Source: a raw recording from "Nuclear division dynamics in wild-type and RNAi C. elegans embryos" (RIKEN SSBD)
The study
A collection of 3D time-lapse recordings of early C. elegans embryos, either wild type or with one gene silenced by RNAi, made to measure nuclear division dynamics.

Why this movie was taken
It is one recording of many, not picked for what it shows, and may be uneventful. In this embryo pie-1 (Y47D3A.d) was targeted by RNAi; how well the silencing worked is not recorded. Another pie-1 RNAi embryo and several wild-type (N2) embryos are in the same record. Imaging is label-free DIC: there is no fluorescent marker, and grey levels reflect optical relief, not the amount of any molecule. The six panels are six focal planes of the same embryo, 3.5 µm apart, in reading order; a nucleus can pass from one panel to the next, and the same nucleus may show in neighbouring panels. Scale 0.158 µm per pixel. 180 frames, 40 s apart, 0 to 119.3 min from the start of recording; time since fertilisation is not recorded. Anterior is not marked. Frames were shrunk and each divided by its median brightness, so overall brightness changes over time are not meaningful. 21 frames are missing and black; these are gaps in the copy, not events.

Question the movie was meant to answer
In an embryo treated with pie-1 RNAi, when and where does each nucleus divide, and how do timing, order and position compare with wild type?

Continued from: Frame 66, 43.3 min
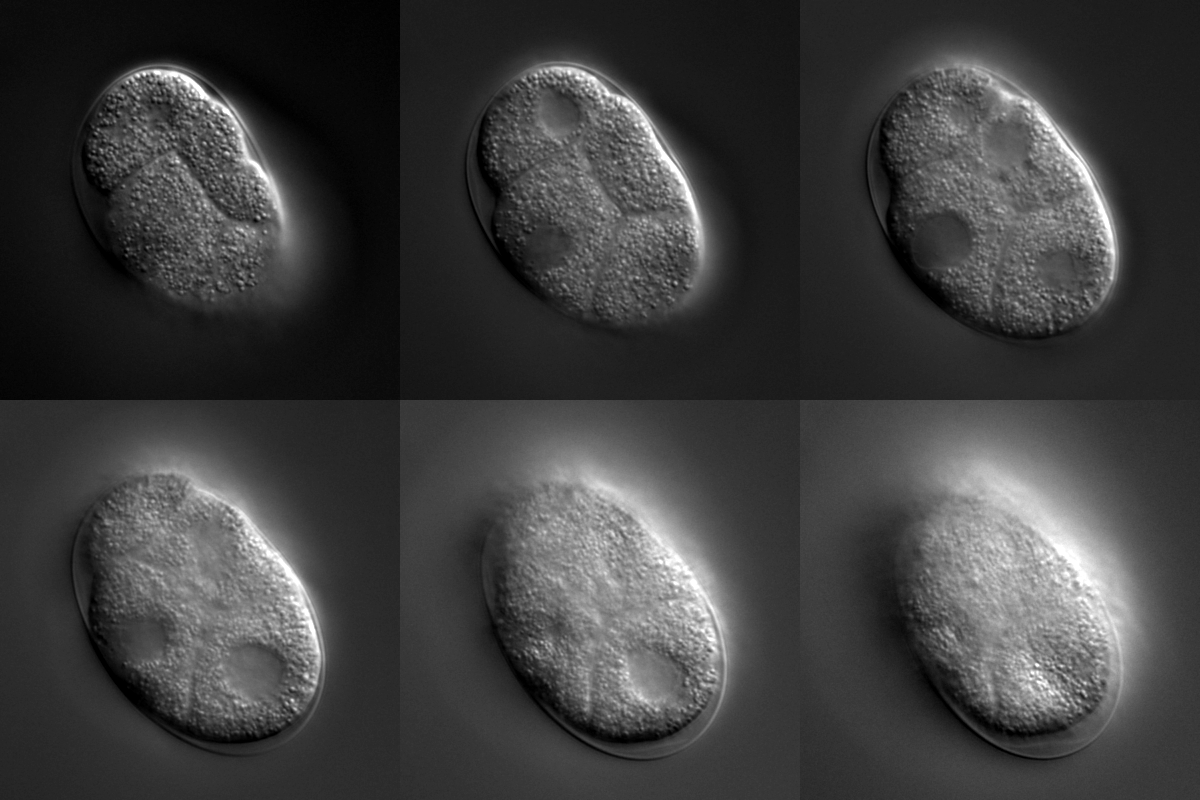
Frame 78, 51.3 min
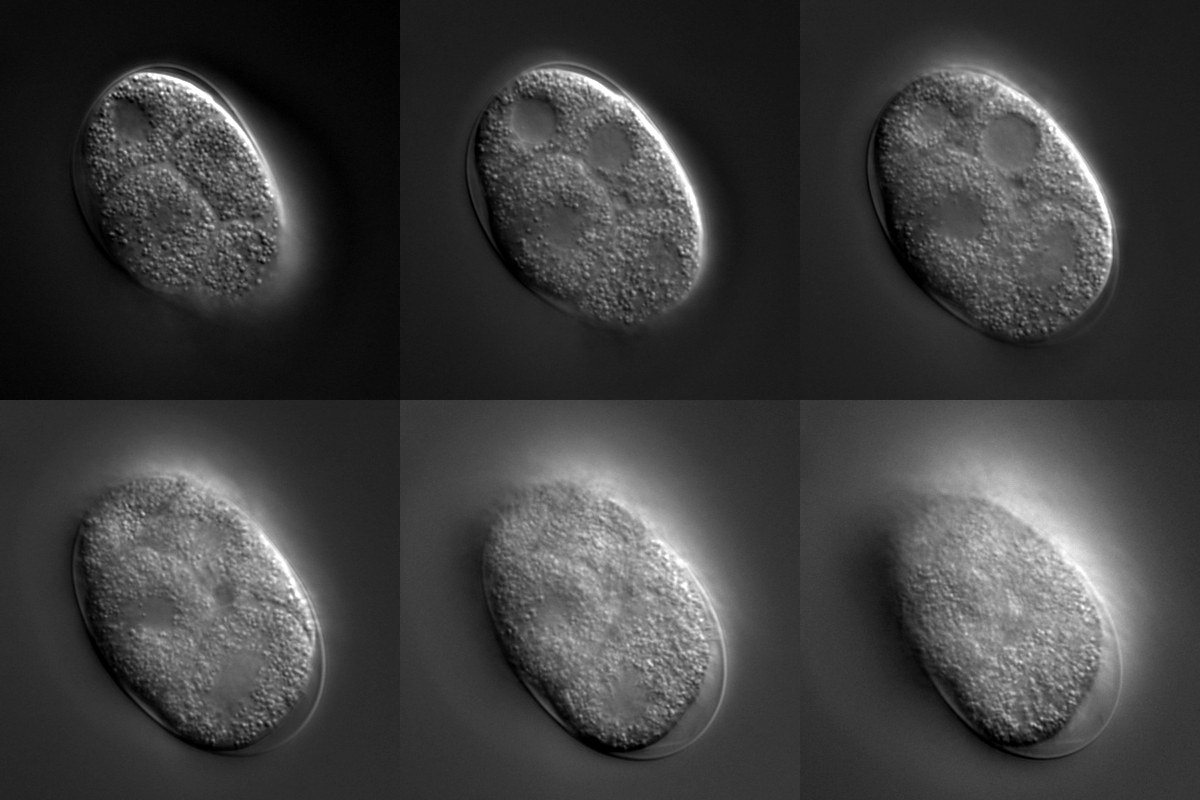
ABa and ABp have now entered mitosis almost together, while EMS and P2 remain in interphase with round, smooth nuclei. ABa appears to lead slightly: its nucleus softened around 48.7 min and became a diffuse clear zone by 50.0 min. ABp still had a recognisable nucleus then, and it is now an irregular patch. This dates both envelope breakdowns to roughly 49–51 min. ABa's clear zone spans several planes, so its spindle may be tilted in depth, but chromosome separation is not resolved.

ABp rounded up beforehand, turning its straight border with P2 into a convex one, probably through rising mitotic cortical tension. EMS's nucleus enlarged, while P2's remained smaller and moved shallower.

From AB's loss of its clear nucleus to that of its daughters took about 24 min, against 13 min in two N2 embryos and about 15 in the other *pie-1* RNAi embryo. This embryo is therefore nearly twice as slow as wild type in the AB lineage, where PIE-1 is not expected to act, and its sibling is not; temperature or another stress is likelier than loss of PIE-1. The AB-first order is normal.

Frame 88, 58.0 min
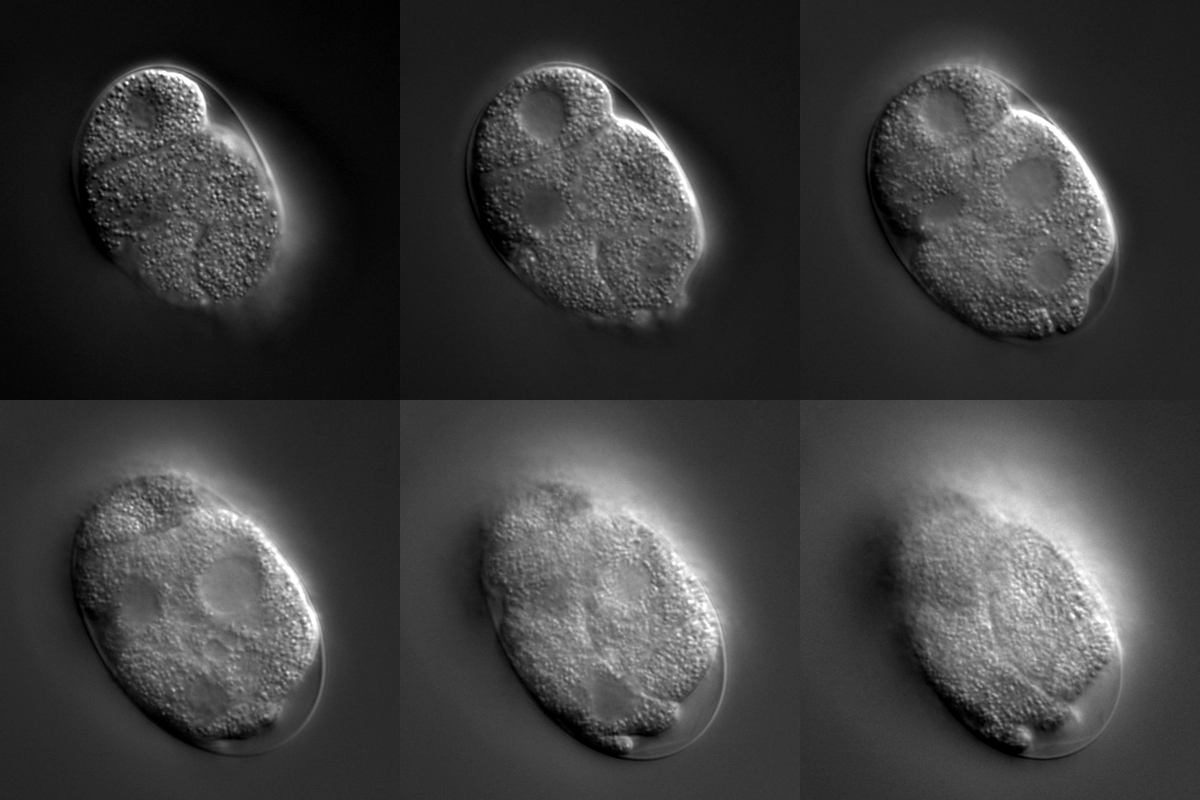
The two AB daughters have completed mitosis, giving a six-cell embryo in which EMS and P2 have yet to divide. ABa's furrow cut in from the anterior end by 52.7 min and was deep by 53.3 min. The notch had largely closed by 56 min as the daughters pressed together, leaving small, probably cortical, blebs in the free eggshell space. ABa's daughter nuclei have reformed at different depths, supporting the tilted spindle I suggested. ABp's cleavage is harder to see: yolk-free nuclear profiles recur through several planes in nearly the same place, so its daughters are probably stacked in depth. In wild type, both cells divide with a left–right component.

EMS's nucleus is still outlined but has moved deeper. P2's also persists, and P2 has rounded up, opening a growing notch against EMS from about 54.7 min. Rising cortical tension before mitosis could explain this, but envelope breakdown is not evident in either cell, so their order remains untested.

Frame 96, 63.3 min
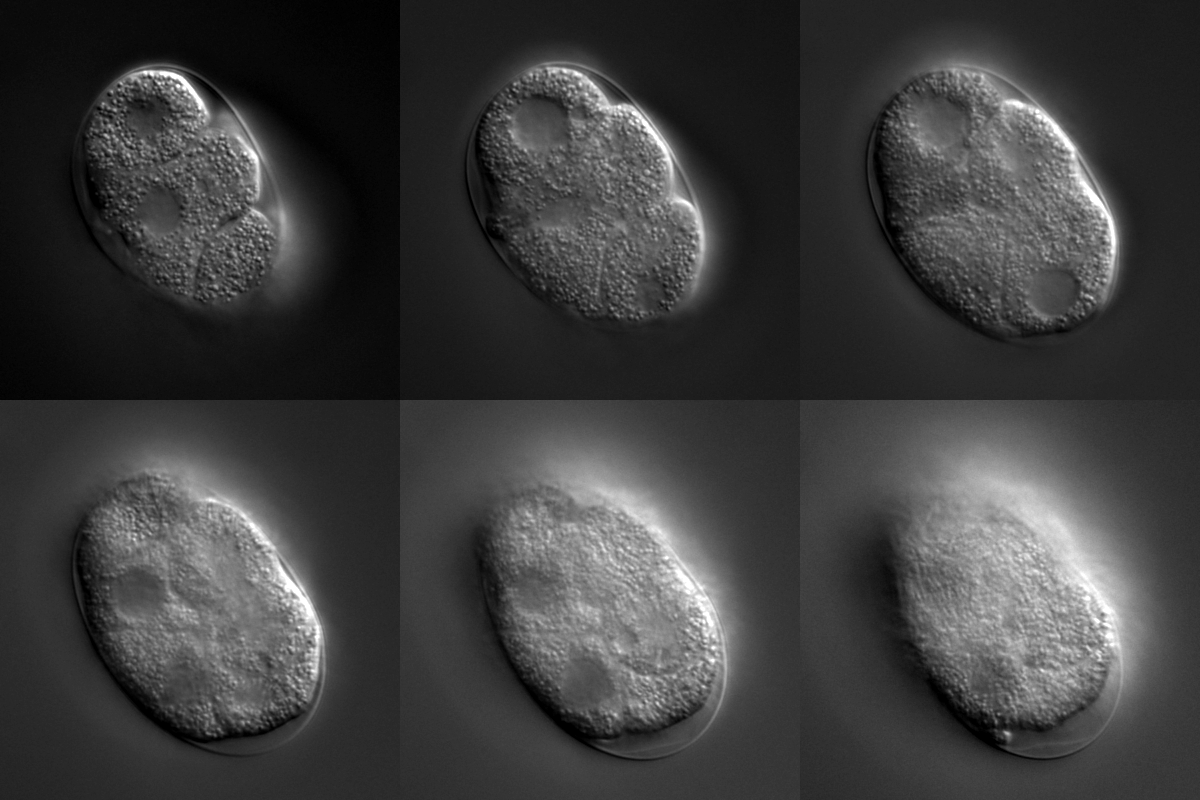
EMS has now entered mitosis while P2 remains in interphase, preserving the normal EMS-before-P2 order. EMS's large nucleus loses its sharp outline over about 60–62 min, leaving a diffuse granule-poor zone through the middle planes. This dates envelope breakdown; a clear patch toward P2 may be part of a tilted spindle, but chromosome separation is not resolved. From 62.6 min a cleft opens where EMS meets the nearer ABa daughter, probably because EMS's mitotic cortex rounds up, although an early furrow cannot be excluded.

P2's nucleus is still large and smooth-edged, so P2 has not hurried to match EMS despite the EMS-like fate known in *pie-1* mutants. EMS trails ABa and ABp by about 10–11 min, against roughly 3–5 min in two N2 embryos and in the other *pie-1* RNAi embryo, so this lag too is stretched in this embryo only.

ABp's daughters now show separate nuclei, one shallow and one deep, supporting their stacking in depth. All four AB granddaughters appear to be in interphase.

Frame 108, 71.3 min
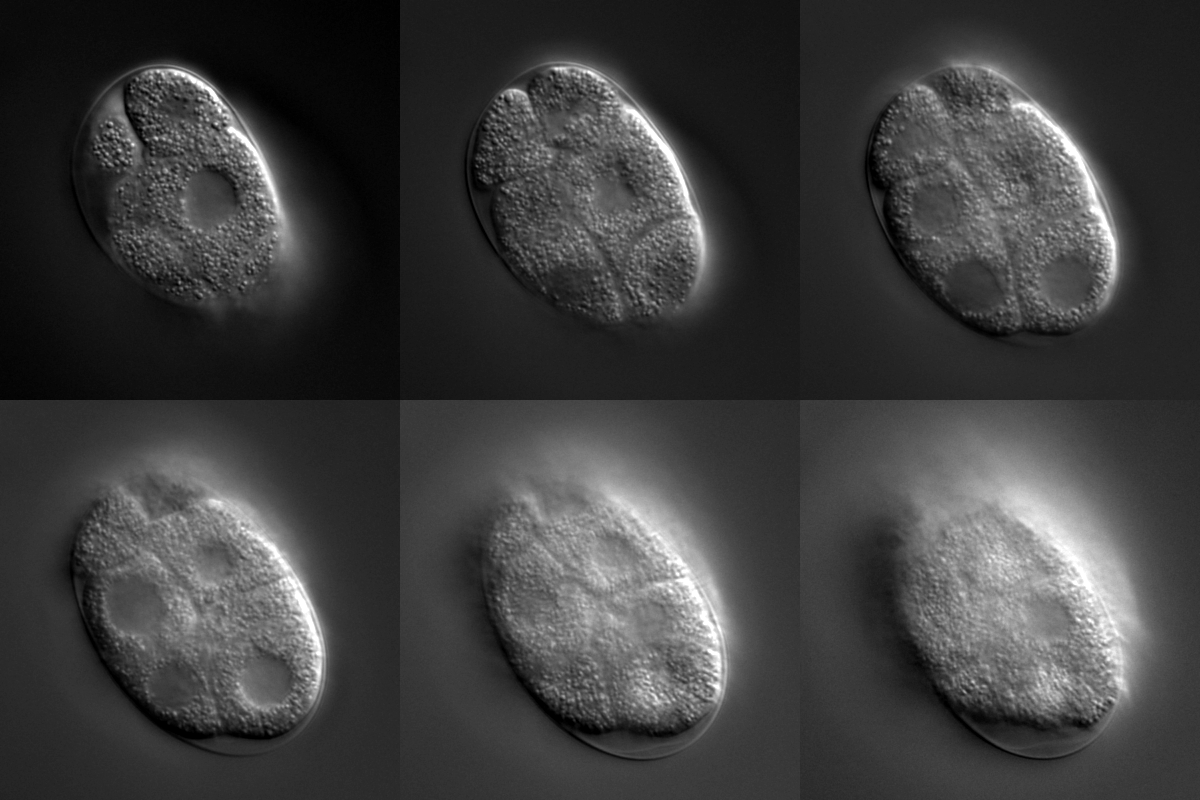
EMS has divided, and P2 is now dividing in its turn, while all four AB granddaughters are still in interphase. The cleft on EMS's flank reached the deep planes by 64.6 min and became a partition there by about 66–67 min. Two nuclei have since reformed on either side: MS anteriorly and deeper, E shallower and next to P2.

P2, the shallow cell at the posterior pole, kept a clear nucleus until about 68.7 min, lost it by 70.0 min, and is split by a deep cleft from 70.7 to 71.3 min. The two products are C and P3, but which is which is not yet clear. The AB granddaughters all keep large, round, smooth nuclei, two of them near the anterior end and two further back.

The order EMS, then P2, then the AB granddaughters is the wild-type one. P2 loses its nucleus about 7 min after EMS, compared with 3–4 min in two N2 embryos and about 5 min in the other *pie-1* RNAi embryo. P2 therefore shows no EMS-like speed, and its lag has stretched less than P1's did behind AB. Division timing alone cannot show whether P2 has switched to an EMS-like fate.

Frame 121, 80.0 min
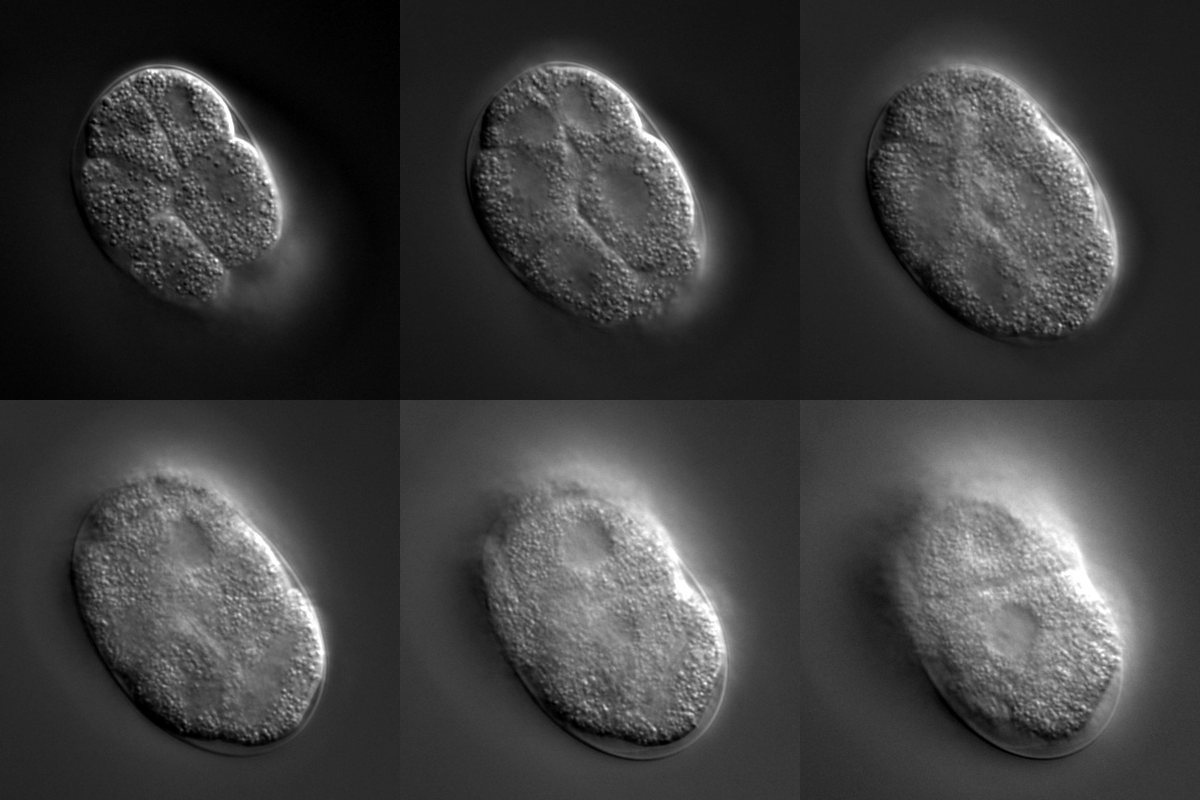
The four AB granddaughters are now entering mitosis within a few minutes of one another, after P2 has finished cleaving. The partition in P2 was complete by 72.6 min, and its daughters, C and P3, rebuilt small round nuclei side by side at the posterior by about 75 min.

The ABa daughter nearest the anterior flank led: its nucleus, sharp at 74.0 min, became a soft patch by about 76 min. The shallow ABp daughter's nucleus spread into a diffuse clear zone over 77–78 min, and the deep ABp daughter and the other ABa daughter lost their outlines over about 78–80 min. Notches deepen between these cells as their cortices round up. Such a short spread fits the near-synchrony of wild-type AB cells, which share cytoplasm of similar composition.

MS and E keep round, smooth nuclei in the deepest planes, so they remain in interphase.

The embryo has also rolled about its long axis since about 66 min. The deep ABp nucleus and one ABa nucleus have risen by about two planes (7 µm), while the other ABa nucleus and E have sunk by about one.

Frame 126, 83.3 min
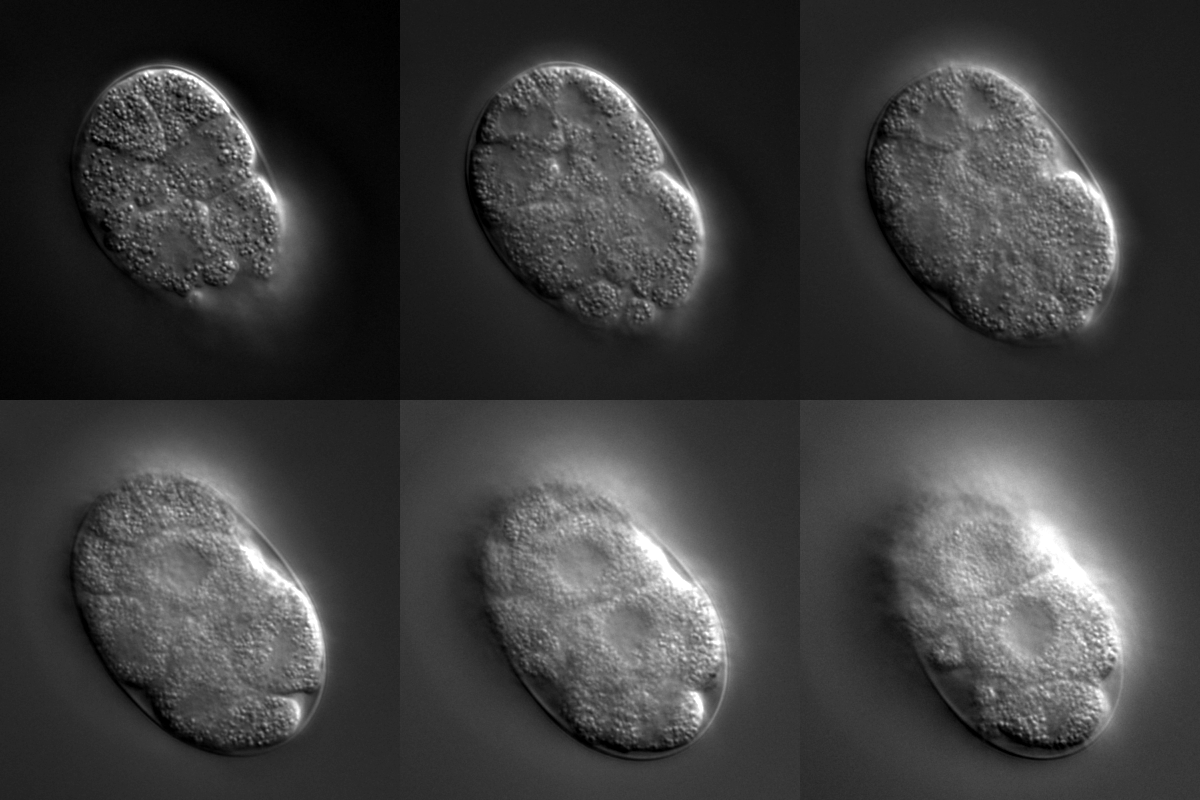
The AB granddaughters are now cleaving, while MS, E and P2's two daughters stay in interphase. At the anterior end an ABa daughter pushed out a granular lobe at 80.6–81.3 min, and by 81.3 min clefts had cut in from both flanks in the deeper planes, parting the anterior cells. Small lobes remain there, probably blebs of the contracting cortex near the poles of the dividing cells.

The shallow ABp daughter follows almost alongside. The old notch against ABa's descendants smoothed out, and a new cleft across its flank was deep by 82.6 min, roughly 5 min after its nucleus spread and faded. The other two AB granddaughters have lost their nuclei as well, and their boundaries are too crowded for me to time each furrow.

The two large nuclei in the deepest planes, separated by a straight boundary, are E posteriorly and MS anteriorly; both stay round and smooth. The near-synchrony of the AB cells and their place after P2 match wild type, so neither step shows a *pie-1* effect. The pace is still slow.

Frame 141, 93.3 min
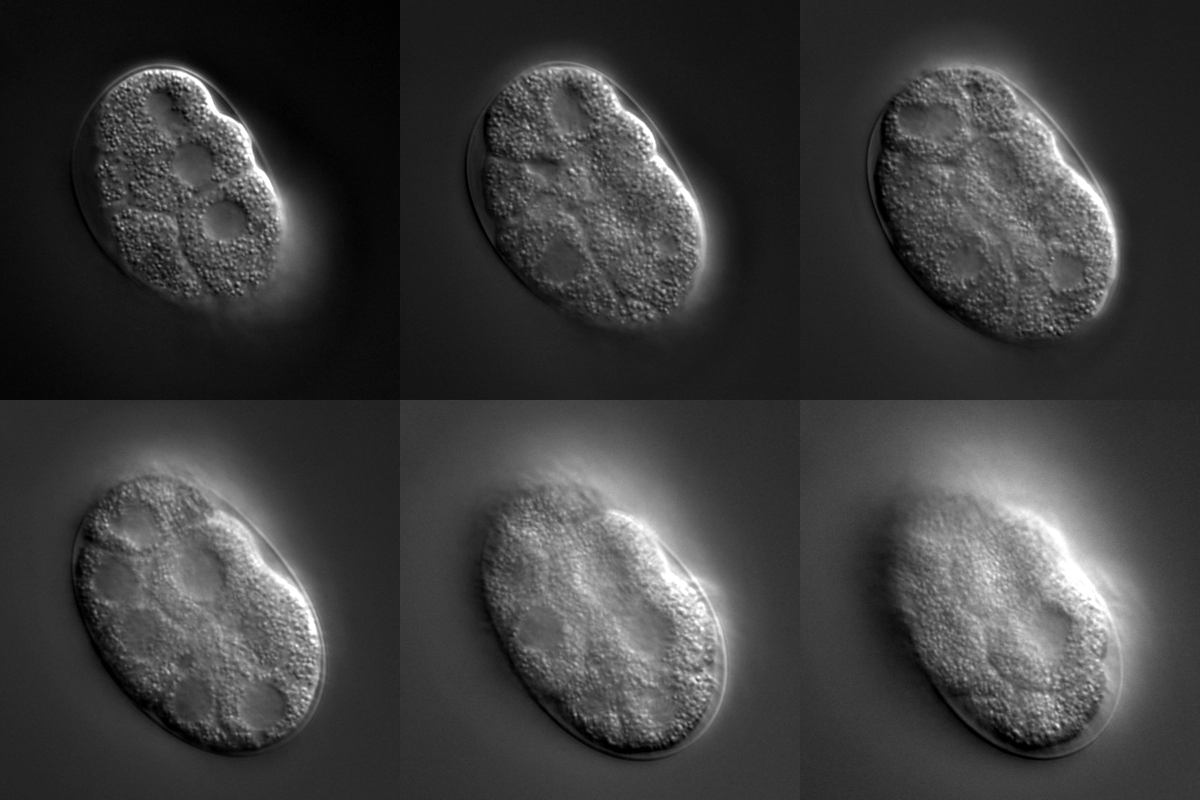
The embryo is now almost entirely in interphase, with the recently divided AB cells rebuilding their nuclei. By about 85 min the anterior clefts and blebs had closed, probably as cortical tension fell and the sisters adhered. Clear patches in the anterior cells then grew into round, yolk-free nuclei, two of them side by side by 93.3 min, so ABa's descendants have divided. Nuclei also swelled in the two shallow flank cells born from the shallow ABp daughter from about 88 min, confirming its cleavage.

I count roughly ten to twelve nuclei. Twelve would be eight AB cells, MS, E and P2's two daughters, the stage expected once the AB granddaughters have divided.

The two large, deep nuclei are those of MS and E. They have stayed intact for almost 30 min since EMS cleaved, while P2's daughters hold enlarged, round nuclei at the posterior. E has moved shallower and C or P3 on the opposite flank has sunk, so the embryo is rolling back in the opposite sense to its earlier roll. Softer outlines of MS and E may partly reflect this movement.

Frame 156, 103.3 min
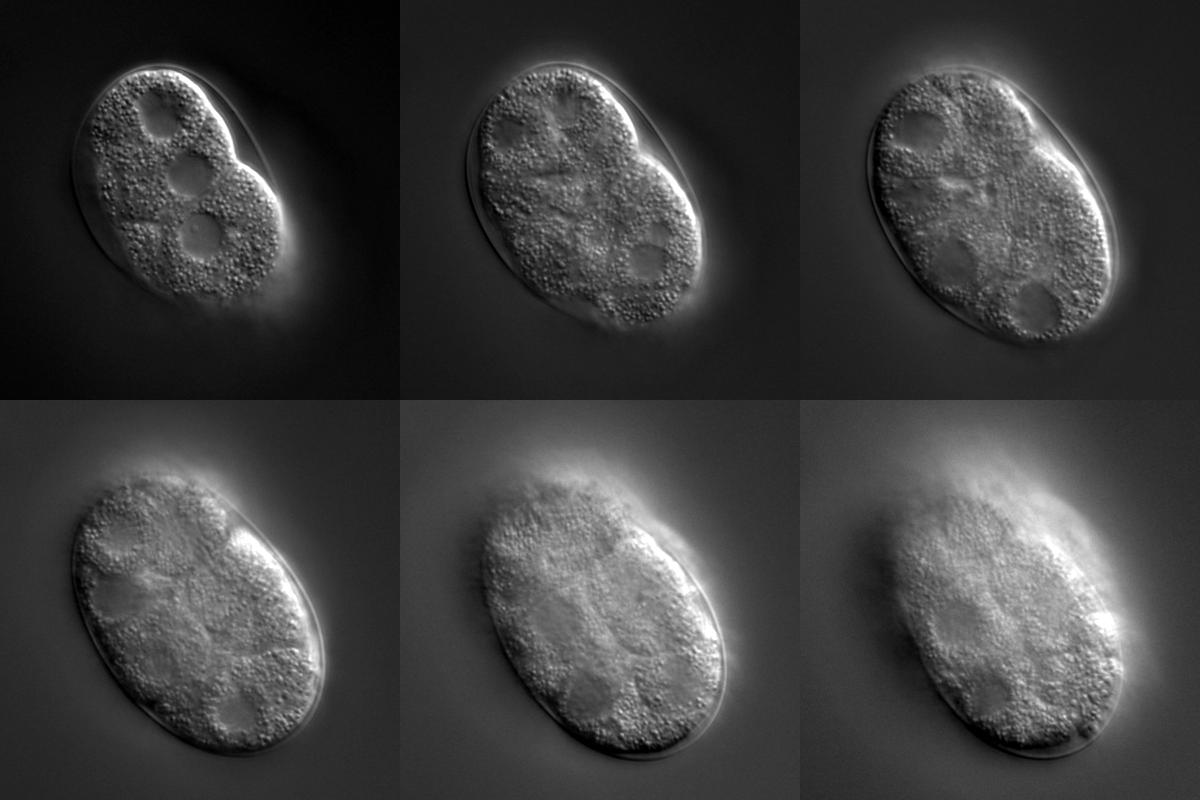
MS and E have now entered mitosis nearly together and are probably cleaving. Both nuclei were visible at 93.3 min. By 96.6 min only diffuse granule-poor zones remained, and these too had faded by 98.6 min, so I place envelope breakdown at about 94–98 min. Notches then deepened along that flank, and by 103.3 min clefts are sharp in the deeper planes. These could be furrows or neighbours parting as mitotic cortices round up; daughter nuclei are not yet resolved.

The remaining cells, eight AB cells and P2's two daughters, stay in interphase with round, enlarged nuclei. These nuclei shifted coherently, shallower on one flank and deeper on the other, as the embryo rolled. That may account for some of the deep nuclei's fading, but no intact nucleus reappears along the flank they would have moved to.

Near-simultaneous entry fits sisters. They lost their clear nuclei about 33 min after EMS lost its own, against about 18–20 min in an N2 embryo. The order, MS and E before the eight AB cells, is the wild-type one.

